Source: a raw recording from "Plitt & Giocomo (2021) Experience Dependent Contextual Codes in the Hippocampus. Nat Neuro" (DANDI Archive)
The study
Head-fixed mice run along virtual-reality linear tracks whose appearance is blended between two extremes (morph 0 and 1) while hippocampal CA1 is imaged through an implanted cannula. It asks how prior experience shapes CA1 representation of position and context. 'Rare morph' mice trained largely on the extremes; 'frequent morph' mice saw all morphs equally often.

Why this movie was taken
One of many sessions; this excerpt was not chosen for its content. Awake female frequent-morph mouse F5 (CaMKII-cre); two-photon imaging of the CA1 pyramidal layer, GCaMP6f in excitatory neurons (brighter as calcium rises). Left: fluorescence. Right: same field, rise above each pixel's clip median divided by local noise; fine speckle is noise, and steadily bright cells may not show. Clip 0-44.95 s, 140 frames, about 0.32 s apart (5 raw frames averaged, aligned, smoothed over neighbouring frames, so fast timing is blurred). Scale not recorded. Laps: 11 (morph 1) to 0.5 s; 12 (0.75) 2.8-19.2 s; 13 (0.25) 21.3-34.2 s; 14 (0) from 36.2 s. Rewards: 15.1, 28.6, 43.7 s. Licking: 4.6-14.0, 15.1-16.9, 27.9-30.5, 43.7-45.0 s. Slowest running: about 28-30 s (6 cm/s).

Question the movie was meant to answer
Which CA1 cells are active, when and where in the field, as the mouse runs differently blended tracks, and does activity relate to position, track or reward?

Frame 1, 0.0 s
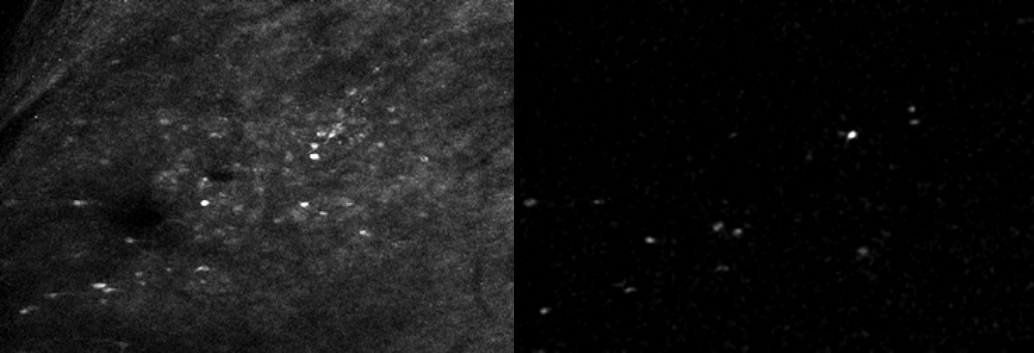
The CA1 pyramidal layer holds excitatory neurons that combine input from CA3 and entorhinal cortex. In a running rodent many of them act as place cells, each firing over a limited stretch of track, so a small, changing subset represents each position; changing the context can alter which cells fire or how strongly (remapping). GCaMP6f reports this indirectly: spike bursts admit calcium, and the sensor brightens quickly, then fades over several hundred milliseconds or longer. By blending the two track appearances, the experiment asks whether this population code shifts gradually or switches, in a mouse that has met all blends equally often.

At this moment the mouse is finishing lap 11 on the morph 1 track, and activity is sparse. About a dozen scattered cells stand above their own median, the strongest within the central cluster of bright cells, while most of the layer is quiet. These cells are spread out rather than neighbouring, which fits the known weak topography of CA1 place coding, but one frame cannot show position tuning. Several very bright cells barely register as a rise, so their calcium signal or sensor level is probably high throughout. The dark gaps are probably vessels or tissue outside the cell layer.

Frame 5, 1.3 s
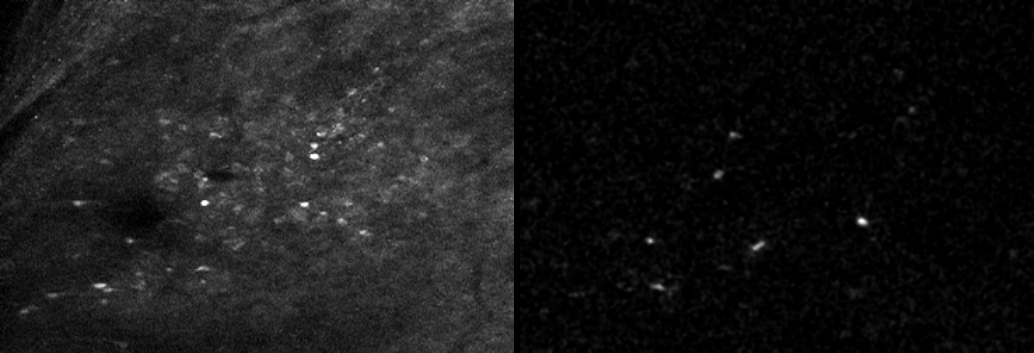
CA1 is swapping one small active set for another as the mouse leaves lap 11, which ended at 0.5 s, and enters the gap before lap 12. The strongest cell, in the central cluster, fades over roughly a second, and most of the other initially active cells drop back too. This fits calcium being cleared and GCaMP6f releasing it after firing slows or stops. From about 1.0 s other cells take over: one beside the small dark gap and one right of centre rise first, the latter strengthening by 1.3 s, when an elongated cell between and below them joins. At least one cell on the left stays active throughout.

The newcomers lie among quiet neighbours, so the turnover is by individual cells rather than a spreading wave. It probably reflects the loss of end-of-track input and firing tied to the between-lap period, but spontaneous bursts would look the same; later lap endings can test this.

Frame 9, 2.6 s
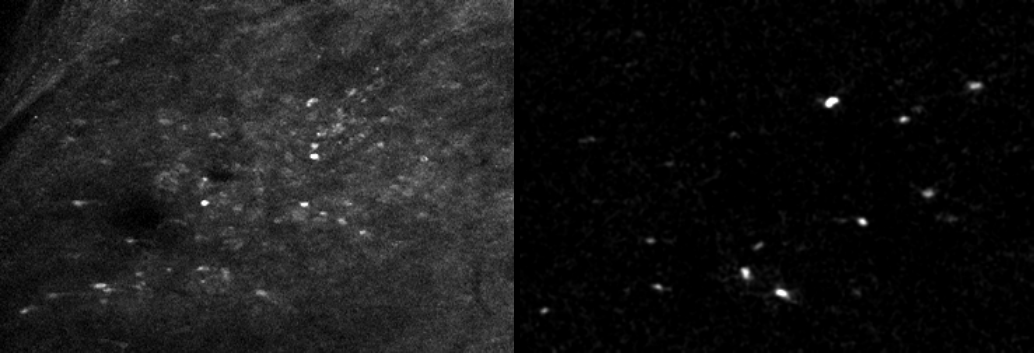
CA1 keeps handing activity from cell to cell through the gap between laps, as expected if cells fire at different times or distances after a lap ends. The elongated cell peaks at about 1.6-1.9 s and has nearly faded by 2.6 s. A cell at the upper right rises from 1.6 s and is declining by then, while one above the central cluster appears at 1.9 s and becomes strong by 2.3 s. Two cells in the lower part of the layer follow, brightest at 2.6 s, with weaker newcomers farther right. The cell right of centre stays bright throughout, longer than one brief burst should last with GCaMP6f, so it probably fires repeatedly.

Most of these rises begin well before lap 12 starts at 2.8 s, more than frame smoothing should explain, so its track cues are unlikely to drive them. Self-motion, elapsed time or visual input during the gap could, as could chance bursts; a repeat in the next gap (19.2-21.3 s) would favour a real sequence.

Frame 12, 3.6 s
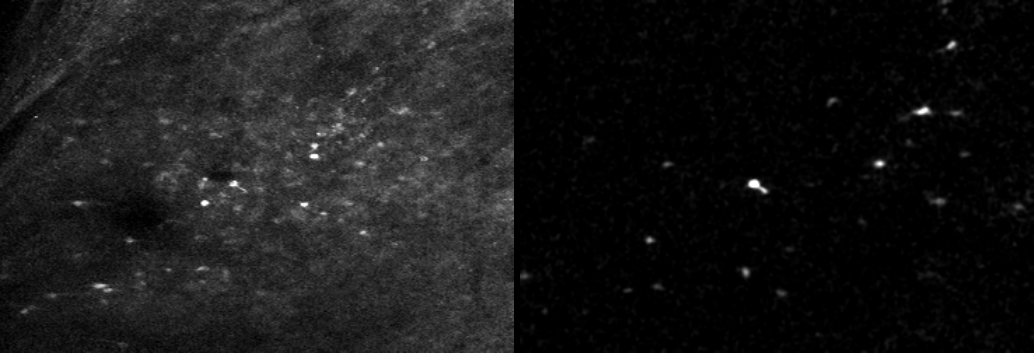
CA1 exchanges its between-lap set for a new one as the mouse starts lap 12 (morph 0.75) at 2.8 s. The gap-active cells hold at 2.9 s and then fade: the cell right of centre is nearly gone by 3.6 s, and the cell above the central cluster and the two lower cells are much dimmer, as expected when firing stops and GCaMP6f decays.

From 3.2 s, a cell beside the small dark gap brightens sharply together with a short process, probably a proximal dendrite lying in the imaging plane, where spikes travelling back from the soma can admit calcium. By 3.6 s, cells farther right and at the upper right have strengthened too. The weak left-hand cell stays on.

These onsets fit start-of-track place cells, and they precede licking (4.6 s), but one transition could equally be a continuation of the gap turnover. Their return at 21.3 and 36.2 s, on different morphs, would test for start-position coding and for remapping.

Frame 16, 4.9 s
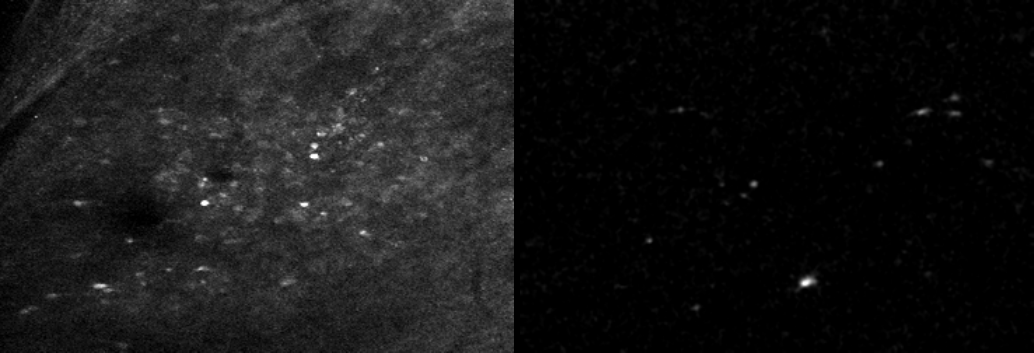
CA1 lets its start-of-lap set fall silent and recruits another cell about 1.5 s into lap 12. The cell beside the small dark gap and the upper-right elongated cell are strongest at 3.6-3.9 s, the cell between them at about 3.9-4.2 s. All three then fade together, leaving weak residues by 4.9 s. The process drops out by about 4.5 s, while its soma is still bright. Thin dendrites clear calcium faster because they have more membrane per volume, though a weaker signal would also sink into noise sooner.

Meanwhile a cell low in the layer, distinct from the two lower gap cells, emerges faintly at 4.2 s and dominates by 4.9 s. Its rise starts near lick onset (4.6 s), and smoothing makes the apparent lead uncertain, so it could follow position, licking or neither. Its response when licking resumes at 15.1 s, farther along the track, could help separate these. The left-hand cell is now fading too, so its activity was prolonged rather than constant.

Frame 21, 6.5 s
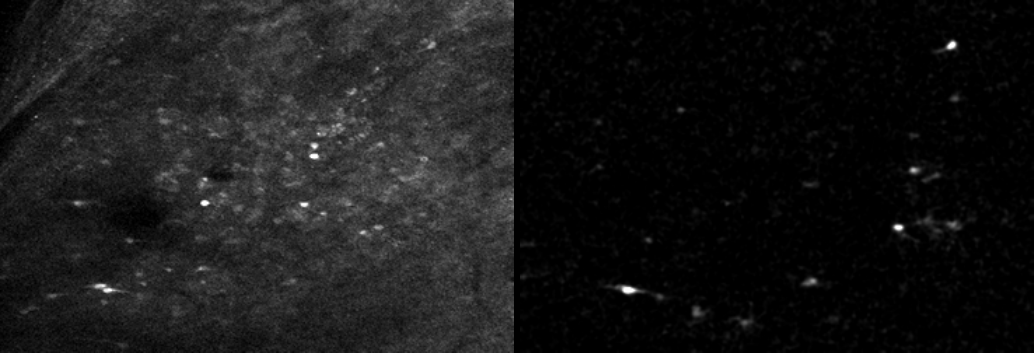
CA1 moves on to another set of cells as the mouse runs further into lap 12. The low cell that dominated at 4.9 s fades by 5.8 s, leaving only a weak signal, although licking continues. Sustained licking therefore does not keep it firing; a position or a response to lick onset remains possible.

An upper-right cell brightens from 5.2 s and stays strong from 5.5 to 6.5 s with its short process, so it probably fires repeatedly, as a running mouse crossing a place field would make it do. From 6.1 s a lower-left cell and one at the right join. By 6.5 s the former is bright along processes on both sides, probably dendrites carrying calcium from back-propagating spikes, and another right-hand cell has appeared. Fainter, diffuse or branching signals nearby are probably dendrites or out-of-focus cells.

These near-coincident onsets could be overlapping place fields or a shared burst; the separated locations argue against spread between neighbours. Later laps are needed to separate position from chance.

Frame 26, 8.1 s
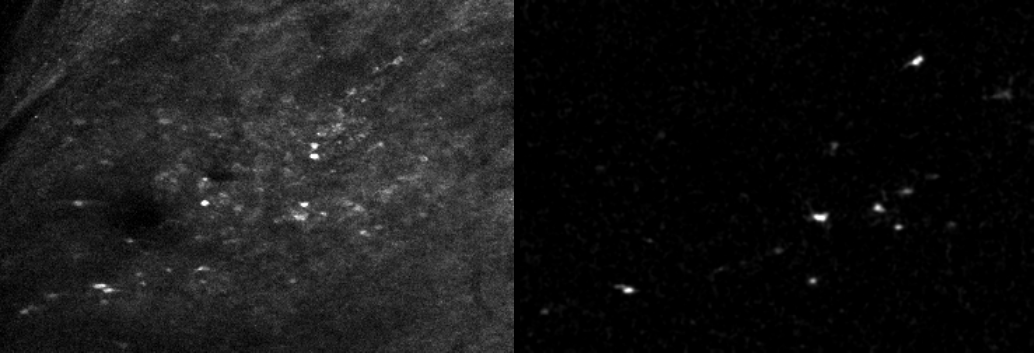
CA1 hands activity on again along lap 12, and because licking continues throughout, steady licking alone cannot explain the turnover. The upper-right cell fades by 7.1 s. Two close right-hand neighbours then peak slightly apart, the rounder at about 6.8-7.1 s and the elongated one at about 7.1-7.4 s, before both dim. Their different time courses suggest two separately firing cells rather than one neuron's signal spreading, while the branching signals below them fade by 7.4 s.

The lower-left cell and the compact right-hand one stay bright longer, to about 7.4 s, then weaken; the lower-left cell's processes fade before its soma, as dendrites did earlier. Such staggered durations fit overlapping place fields of different width, although burst size and GCaMP6f decay also contribute.

The next set includes another upper-right cell, distinct from the faded one, which rises from 7.4 s and is strong by 7.8 s with a short process. A right-hand cell follows at 7.8 s, and one just below a steadily bright central cell jumps up at 8.1 s. Whether these onsets mark positions still needs repeat laps.

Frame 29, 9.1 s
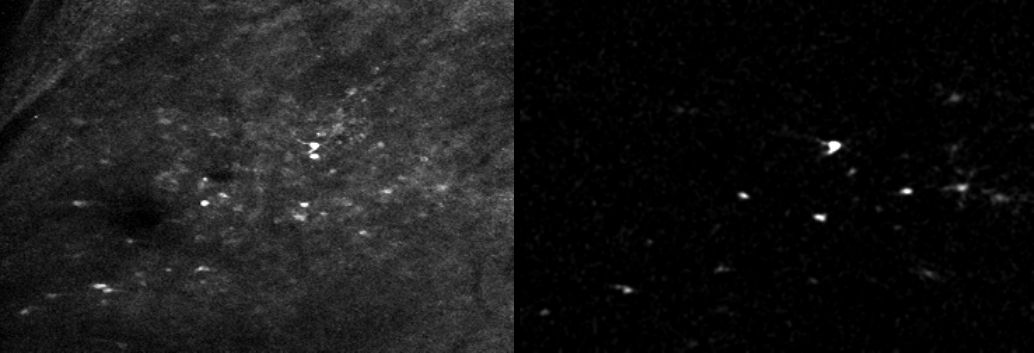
CA1 swaps its set again while licking continues, and one neuron now fires especially hard. The upper cell of the bright central pair goes from a trace at 8.1 s to intense by 8.4 s and stays so to 9.1 s. Fine dendrites light up on both sides, the left-hand ones extending farthest at 8.7 s. Spikes propagating back from the soma would do this, and the strength and spread suggest a burst or repeated firing. A dendritic plateau potential, which can create place fields in CA1, is possible but cannot be identified from this signal. Its close neighbour shows no comparable rise, so the activity is cell-specific.

The upper-right cell and two of the right-hand trio fade, while the third strengthens. A cell near the small dark gap brightens from 8.4 s, and a branching cell farther right emerges by 9.1 s. The cell below the other steadily bright one peaks at about 8.4 s and is declining. This staggered handover fits successive overlapping place fields, still untested by repeat.

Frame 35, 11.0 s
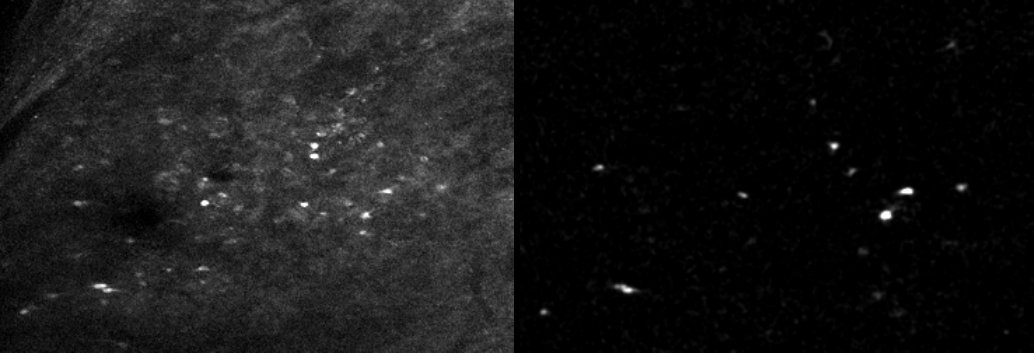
CA1 passes activity to new cells while licking continues. The branching right-hand cell peaks at about 9.4-9.7 s, with several dendrites radiating from its soma. These branches fade by about 10.3 s and the soma is weak by 11.0 s, repeating the earlier order of dendrites before soma. The upper cell of the bright central pair loses its dendritic signal and dims slowly, so its strong firing has probably stopped or eased while calcium and GCaMP6f recover.

A cell above that pair rises at 9.7 s, peaks at 10.0-10.3 s and is nearly gone by 11.0 s: a brief burst or narrow field. Another right-hand cell appears at 10.0 s and becomes strongest by 11.0 s, while the persistent trio member beside it stays bright. Their different onsets suggest separate firing despite a faint process between them.

The lower-left cell that fired at 6.1-7.4 s had faded slowly to a weak signal by about 10.4 s; it now re-brightens by 11.0 s, roughly 110 cm farther along the track. One compact place field would not explain this; two fields or unrelated bursts could.

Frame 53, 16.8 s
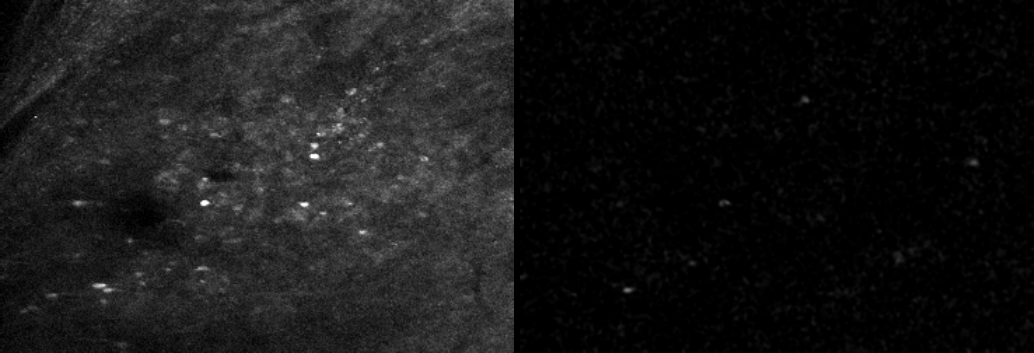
CA1 keeps changing its active set late in lap 12, thins before the reward and becomes very quiet after it. The two strong right-hand cells fade around 12.0 s, when a left-hand cell and the lower-left cell are brightest with processes, probably dendrites; both somata outlast these processes. The lower-left cell brightens again at 14.6-14.9 s and fades only by 16.8 s, suggesting repeated firing. The upper cell of the central pair also re-brightens by about 11.6 s, so its earlier dimming was a pause, not the end of firing.

Other cells take brief turns. The far upper-right cell that fired at 5.2-6.5 s is active again around 11.6-12.0 s, about 140 cm farther on, so like the lower-left cell it is not confined to one compact field. A cell on the right follows at 13.9 s, then one just below the central pair from 14.2 s.

Reward and renewed licking at 15.1 s bring no visible surge; by 16.8 s only faint traces remain. The low cell active near the first lick onset does not return, weakening a general lick-onset explanation. Steadily bright cells remain sharp, making focus loss unlikely. The mouse had slowed to about 17 cm/s, so reduced place-cell drive or a post-reward state change is possible.

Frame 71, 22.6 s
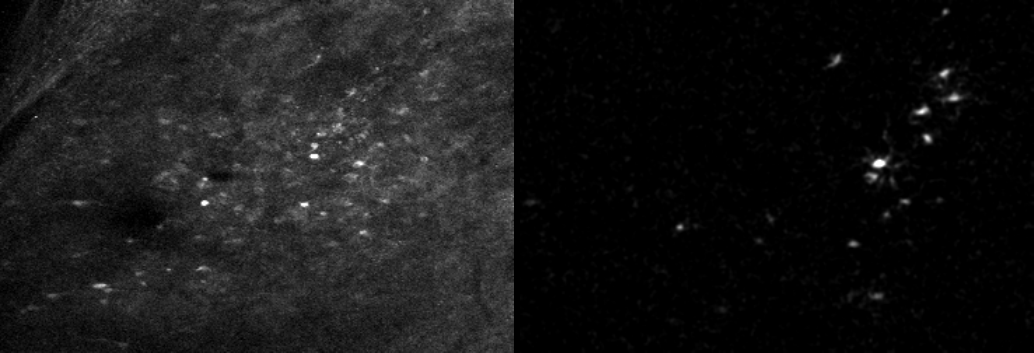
CA1 regains activity after the reward lull, then uses a much smaller set between laps. By 17.8 s, after licking stops, two central cells brighten strongly; the lower one also fired at 8.1-9.1 s. By 18.8 s others have replaced them, including one at the far left that outlasts lap 12 and fades through the gap. This fits end-of-track place fields or changed running state.

Two cells from the first gap return. The one at the edge of the small dark gap is bright at 20.1-20.7 s, and the one right of centre at 21.0-21.7 s, peaking in the same order as before but later after lap end and farther apart. This favours firing tied to the between-lap period with loose timing, although most first-gap cells stay silent.

At 22.6 s, 1.3 s into lap 13 (morph 0.25), cells toward the upper right are active together, and one neuron shows calcium in dendrites radiating from its soma, suggesting strong firing. That neuron and an elongated upper-right cell also fired early in lap 12 (3.6-3.9 s), at roughly similar positions about 20-30 cm apart, so part of the start code is shared across morphs. The start-of-lap cell with a short process beside the dark gap is silent this time. This could be partial remapping, but speed or lap-to-lap variability remain possible.

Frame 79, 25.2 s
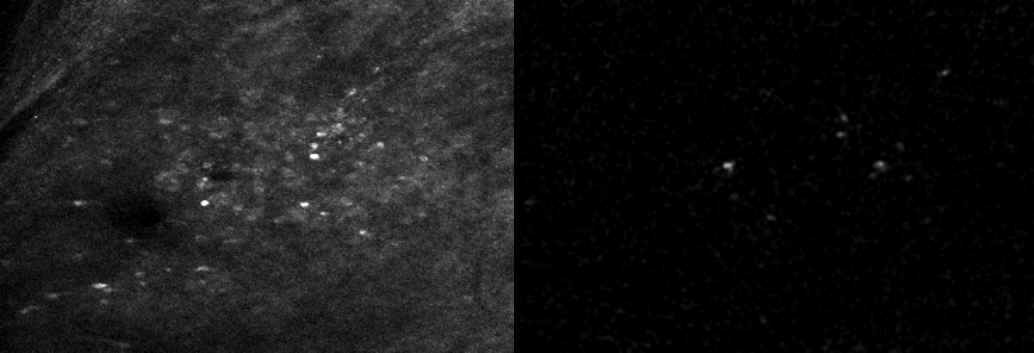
CA1 narrows its early lap 13 set to a few strongly active neurons, then becomes quiet. By 23.0 s an upper-right cell with a short process and the lower neighbour of the dendrite-bearing neuron strengthen, while several upper-right cells fade. The dendrites lose their signal by 23.6 s, although their soma stays bright to 24.3 s, repeating the faster dendritic decline. The neighbour fades sooner than that soma, suggesting a separately firing cell. All three are weak by 24.9 s, probably because firing has eased and GCaMP6f is recovering.

Weaker cells follow above this pair and low in the layer, and by 25.2 s one beside the small dark gap appears. The strong upper-right cell was not active in lap 12. A weaker neighbour just below it was, at about 5.5 s, some 100 cm along that track; it now peaks at 23.0 s, at about 80 cm, which favours a position field shared by morphs 0.75 and 0.25.

This lull comes before licking (27.9 s) and reward (28.6 s), so quiet periods do not require reward, and the mouse is running at about 40 cm/s, so they do not require slowing either. Sparse place-field coverage could explain it.

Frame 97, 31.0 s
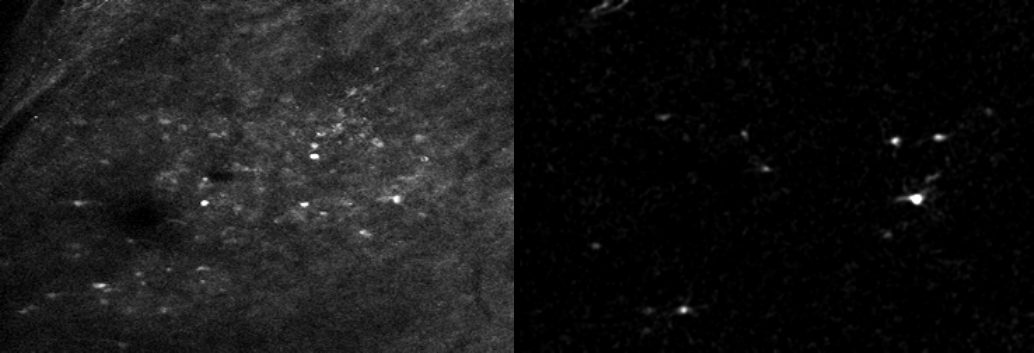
CA1 runs through two more small sets before reward, then falls quiet and recovers. By 26.2 s the cell beside the small dark gap and a pair low in the layer are strong, but all are weak a second later. Upper-right cells follow, and by 28.1 s the neuron that bore dendrites at 22.6 s fires again, its fine branches suggesting strong firing. It is now some 200 cm farther along, so one compact field cannot account for it. It precedes reward (28.6 s), so reward delivery cannot start it; approach position, slowing or lick onset (27.9 s) could. A cell at the other side of the dark gap rises weakly around reward (28.5-29.1 s).

Most cells dim by 29.1 s, and from 29.4 to 30.1 s almost nothing is raised. A lull 1-1.5 s after reward thus repeats lap 12, strengthening a link to the reward period, though running is also slowest here. In other work CA1 place-cell firing falls as animals slow, so reduced drive is possible.

One right-hand cell, faint at 30.1 s, is intense with processes by 31.0 s, alongside scattered others and a lower-left cell. As after lap 12's reward, wider activity returns around the end of licking (30.5 s), here as running resumes.

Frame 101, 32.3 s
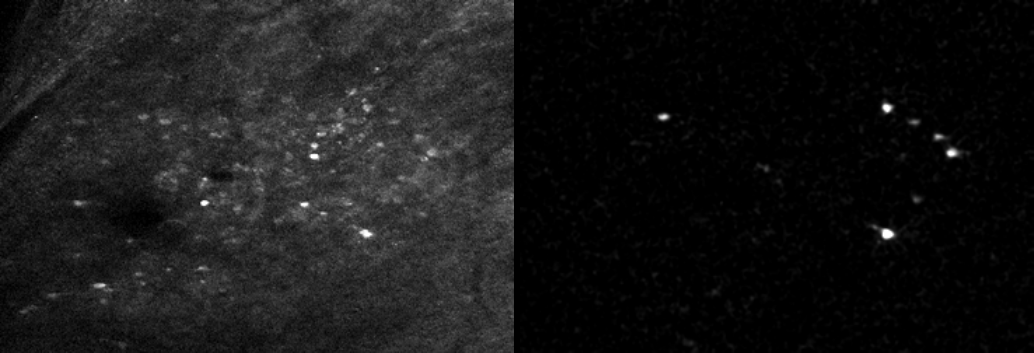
CA1 sustains its post-reward recovery by passing activity through individual cells toward the end of lap 13. The right-hand neuron that was intense at 31.0 s loses its dendritic signal by 31.7 s, while its soma fades more slowly to a trace by 32.3 s, repeating the earlier order of decline. A left-hand cell with a curved process, probably a dendrite, and an elongated right-hand cell peak at about 31.4-31.7 s, then dim. The elongated cell also fired at 13.9 s in lap 12, within about 20 cm of this position, so it behaves like a place cell active on morphs 0.75 and 0.25; licking, absent now, is not required.

A neuron below the fading one rises from 31.4 s and stays strong to 32.3 s, its dendrites still raised. Because thin processes lose signal quickly, this suggests continued firing rather than slow sensor decay alone. Two more right-hand cells take over by 32.0-32.3 s; the upper one also fired at 27.8 s.

The strong central pair seen after lap 12's licking has not appeared. The mouse has not yet reached that pair's position, so this is no evidence for remapping.

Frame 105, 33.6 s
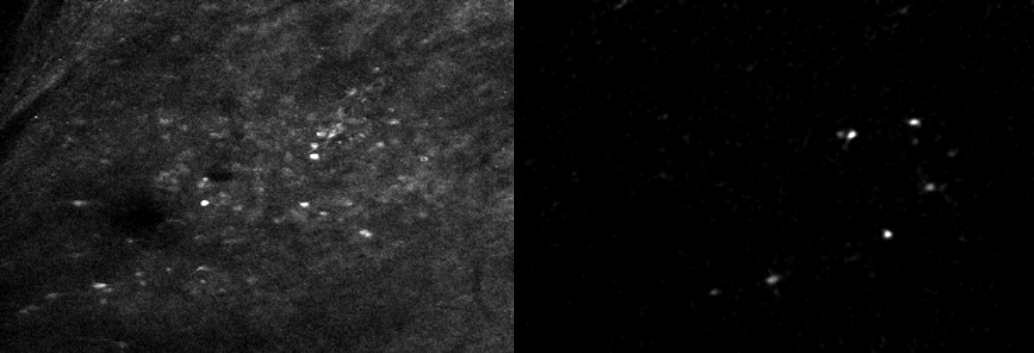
CA1 hands activity to a new set in the last two seconds of lap 13. The dendrite-bearing neuron keeps an intense soma to 33.0 s, but its radiating dendrites are nearly gone by 33.3 s and the soma then dims. Its firing has therefore probably eased, leaving slower somatic decay. The left-hand cell and two strong right-hand cells fade at different times, while an elongated cell between those two rises and stays bright from 33.0 to 33.6 s.

A neuron just above the bright central pair appears at 33.0 s and is strong by 33.3 s with a short process; a fainter neighbour joins it. Two cells low in the layer and a branching right-hand cell rise more weakly.

The neuron above the central pair is the one that was strongest at 0.0 s, at the end of lap 11, and the two events fall at nearly the same place (about 426 and 434 cm). This favours an end-of-track field shared by morphs 1 and 0.25. It did not fire at the end of lap 12, where two other central cells did, so context or lap-to-lap variability also matters.

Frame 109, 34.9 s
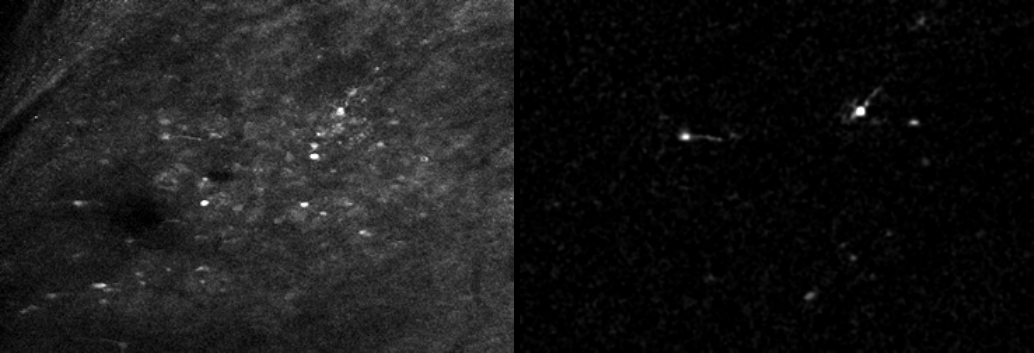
CA1 replaces its end-of-track set with two strongly firing neurons as lap 13 ends at 34.2 s. The pair just above the bright central cells is already dimming by 34.0 s and almost gone by 34.6 s, so its firing probably eased before the track ended. Another cell low in the layer takes a brief turn, peaking at 34.3 s. The upper-right elongated cell lasts longer, fading only by 34.9 s.

A neuron above the fading pair is a trace at 34.3 s and intense by 34.6 s, with calcium in dendrites on both sides. A left-hand neuron follows, bright by 34.9 s, with a long thin process that is probably a dendrite. Their separation and staggered rises suggest individual bursts rather than a spreading signal.

The cell above the central cluster that fired in the first gap is a different neuron, and it stays silent here. These two may be tied to lap end on this track, or may be bursting by chance.

